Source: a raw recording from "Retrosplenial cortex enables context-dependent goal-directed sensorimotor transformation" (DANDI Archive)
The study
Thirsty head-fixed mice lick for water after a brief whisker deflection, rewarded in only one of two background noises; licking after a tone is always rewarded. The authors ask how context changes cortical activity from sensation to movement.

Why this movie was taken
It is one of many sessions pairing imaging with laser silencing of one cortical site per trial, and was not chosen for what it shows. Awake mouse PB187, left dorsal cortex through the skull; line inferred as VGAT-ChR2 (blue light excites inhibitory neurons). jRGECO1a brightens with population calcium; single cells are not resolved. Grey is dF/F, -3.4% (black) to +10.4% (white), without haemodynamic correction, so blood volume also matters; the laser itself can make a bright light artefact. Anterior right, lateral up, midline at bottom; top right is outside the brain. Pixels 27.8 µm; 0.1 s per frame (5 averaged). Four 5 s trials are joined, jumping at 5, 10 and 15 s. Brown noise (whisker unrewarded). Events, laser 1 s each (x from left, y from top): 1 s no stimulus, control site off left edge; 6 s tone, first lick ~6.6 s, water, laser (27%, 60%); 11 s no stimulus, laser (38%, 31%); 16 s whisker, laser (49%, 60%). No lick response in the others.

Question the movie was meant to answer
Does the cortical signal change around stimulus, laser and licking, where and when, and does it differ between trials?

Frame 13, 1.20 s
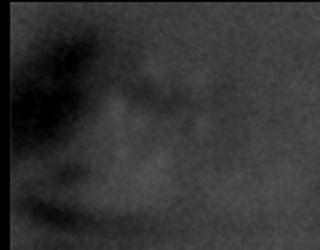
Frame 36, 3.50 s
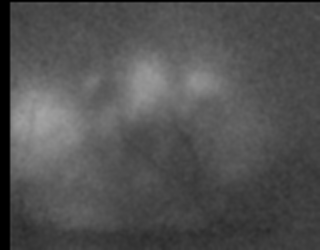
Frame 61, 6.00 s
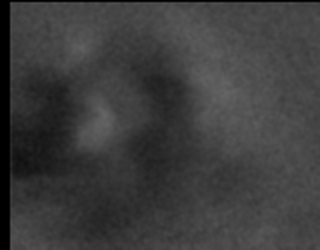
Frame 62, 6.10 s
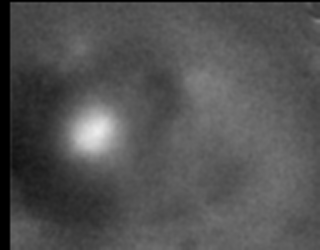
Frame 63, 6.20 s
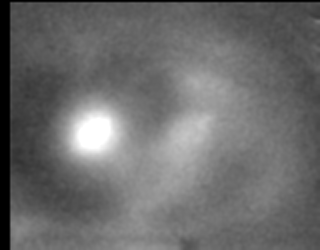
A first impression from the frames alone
Lasers at different sites end in a similar posterior suppression pattern. Late in the control laser (1.7 s) and late in the lateral whisker-cortex laser (11.9 s), the deepest dimming is in nearly the same place: posterolateral visual cortex plus a tongue into medial somatosensory cortex. The light entered at different points. The limb/trunk laser also pulls posterior cortex down late (16.6-17.0 s). If light or local GABA spread set the shape, each pattern should be centred on its own target. A shared end pattern suggests that posterior cortex is a preferred network state once excitatory drive is removed, perhaps through a common thalamic or corticocortical loop. Stray light from the two more posterior beams reaching the same tissue is the simpler alternative. The control deficit alone is in the notes; the similarity between sites is not.

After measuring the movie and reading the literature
Two laser positions dim the same back cortex
In one mouse, a silencing laser aimed at whisker cortex (one trial) and a 'control' laser aimed just off the back of the brain (three trials) ended with a similar dimmed area at the back of the cortex, but a limb-area laser and a frontal laser (one trial each) did not, so this is more likely spreading inhibition plus a control beam that is not neutral than a general resting pattern.

The tests that would settle this could not be run: the files here hold single trials, no opsin-negative jRGECO1a mouse and no haemodynamic correction.

Silencing a patch of cortex removes drive from its neighbours, so dimming beyond the beam is expected. Do beams at different places end in one posterior pattern? For two of the three sites, in one mouse, they roughly do. The single lateral whisker-cortex trial ends with dark posterior and medial cortex resembling all three of three control-beam trials in that mouse (raw r 0.72-0.86; change from baseline 0.63-0.81). In the main movie the two maps start unlike (0.11) and end alike (0.83). Laser-free pairs reach the raw similarity about 1% of the time, but the baseline-corrected one 5.7% of the time, so this pair alone is modest evidence.

The third site does not join. The limb/trunk trial ends in a ring around its beam (r 0.22-0.25), though its posterior cortex falls late and its change map shares r=0.50 with the whisker-cortex map. A frontal beam left posterior cortex brighter (one trial). A posterior end state reached from any site is not supported.

What repeats is that the supposedly neutral control beam is followed by posterior dimming: four of five control trials in two calcium-indicator mice; the exception had licking. In the four, dimming reaches visual cortex at 0.1 s and the next region forward at 0.3 s; beyond that the order is inconsistent. The second mouse's map differs from the first's (r 0.36). The tdTomato mouse shows none in three trials, but it licked in all of them, so it is a weak control and cannot separate ChR2 activation from vision.

My reading, inferred at about 55%, is scattered light recruiting inhibitory cells at the posterior edge, and whisker-cortex silencing spreading into the same territory. Spread beyond light through cortical coupling is published for this line. Against simple spread, whisker-cortex dimming is as deep 3.6-4.7 mm behind the beam as near it. Its apparent anterior sparing fades as change from baseline (-2.4%), and two beams in other mice show no posterior bias. A visual response to blue light and chance dips stay open at about 15% each.

Processing matters: subtracting each pixel's 25th percentile affects raw maps, the display floor clips 2-8% of pixels, and the excerpt is four chosen trials. None can easily create a laser-locked posterior drop repeating in four trials.

The paper already reports widespread decrease with whisker-cortex inhibition and site-dependent effects. I found no mention of control-beam dimming in the passages read.

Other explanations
1) Preferred posterior network state (the reader's): about 10%. For: maps converge in time; (16,60) matches the whisker-cortex map at 0.81; limb change map matches it at 0.50; laser-free windows match it up to 0.81 and a second spontaneous mode at |r|=0.81 (0.48 for control). Against: limb (raw) and frontal beams do not reach it; matching laser-free windows in main are shallow and at 12.9-13.4 s, soon after that laser; first mode (58% of variance) has r 0.0 and 0.08; no-laser session at most 0.52 and 0.68.
2) Chance spontaneous dip in single trials: about 15%. For: raw r is only at the 99th percentile and change r about the 94th of the nulls; visual cortex dips spontaneously near 3.0 s. Against: 3 of 3 PB187 control trials resemble the whisker-cortex map and dips are below every laser-free window. The tongue is least secure.
3) Mouse sees the blue light and visual cortex is then suppressed: about 15%. For: control light off the brain changes visual cortex from 0.1 s in 4 of 4 no-lick trials, which retinal input could also do; opsin-free 473 nm light modulates visual cortex in darkness. Against: that effect was mainly excitation near 140 ms; frontal beam gave no dip (1 trial); paper saw no widespread inhibition in opsin-negative mice, wS1 and wM1/2 beams only.
4) Blood volume, drift, artefact: about 5%. Against: 0.1 s onset; corner outside brain 0.1-0.3% in the three no-lick trials; tdTomato unlike, but with licks.

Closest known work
Nearest opened: PMC6892606 (Li 2019, passages). Same: VGAT-ChR2 silencing spreads >1 mm beyond light by cortical coupling, seen at 2 mm, and light tails recruit interneurons >1 mm away. Differs: spikes, no maps compared between sites.
PMC13313688 (opened, passages): same data; widespread decrease with wS1 inhibition. No late-map comparison or control-beam dimming in passages read.
PMC8795561 (opened, passages): S1 forelimb, M1 or S2 silencing suppresses downstream networks in fMRI; anaesthetised, different readout.
PMC11543908 (opened, passages): 473 nm light without opsin modulates visual cortex in darkness; mainly excitation.
PMC8457825 and PMC4686123: abstracts only.
Left as new: only the descriptive likeness of one whisker-cortex map to three control-beam maps in one mouse, and a control beam followed by posterior dimming in 4 of 5 trials (two mice).

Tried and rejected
Withdrawn from my first version: that anterior cortex is spared (as change it falls by 2.4%) and that the tongue is absent from other control trials (as change it falls by 1.1 and 2.6%). Leading spontaneous mode as explanation (r near 0). Visual cortex alone as explanation (r 0.79 without it). Extending the pattern to limb and frontal beams and to PB189's control trial (change r 0.05) failed. Radial spread alone failed for whisker cortex. Not possible here: averages per site, no-laser trials interleaved with control beam, opsin-negative jRGECO1a, electrodes, haemodynamic correction.

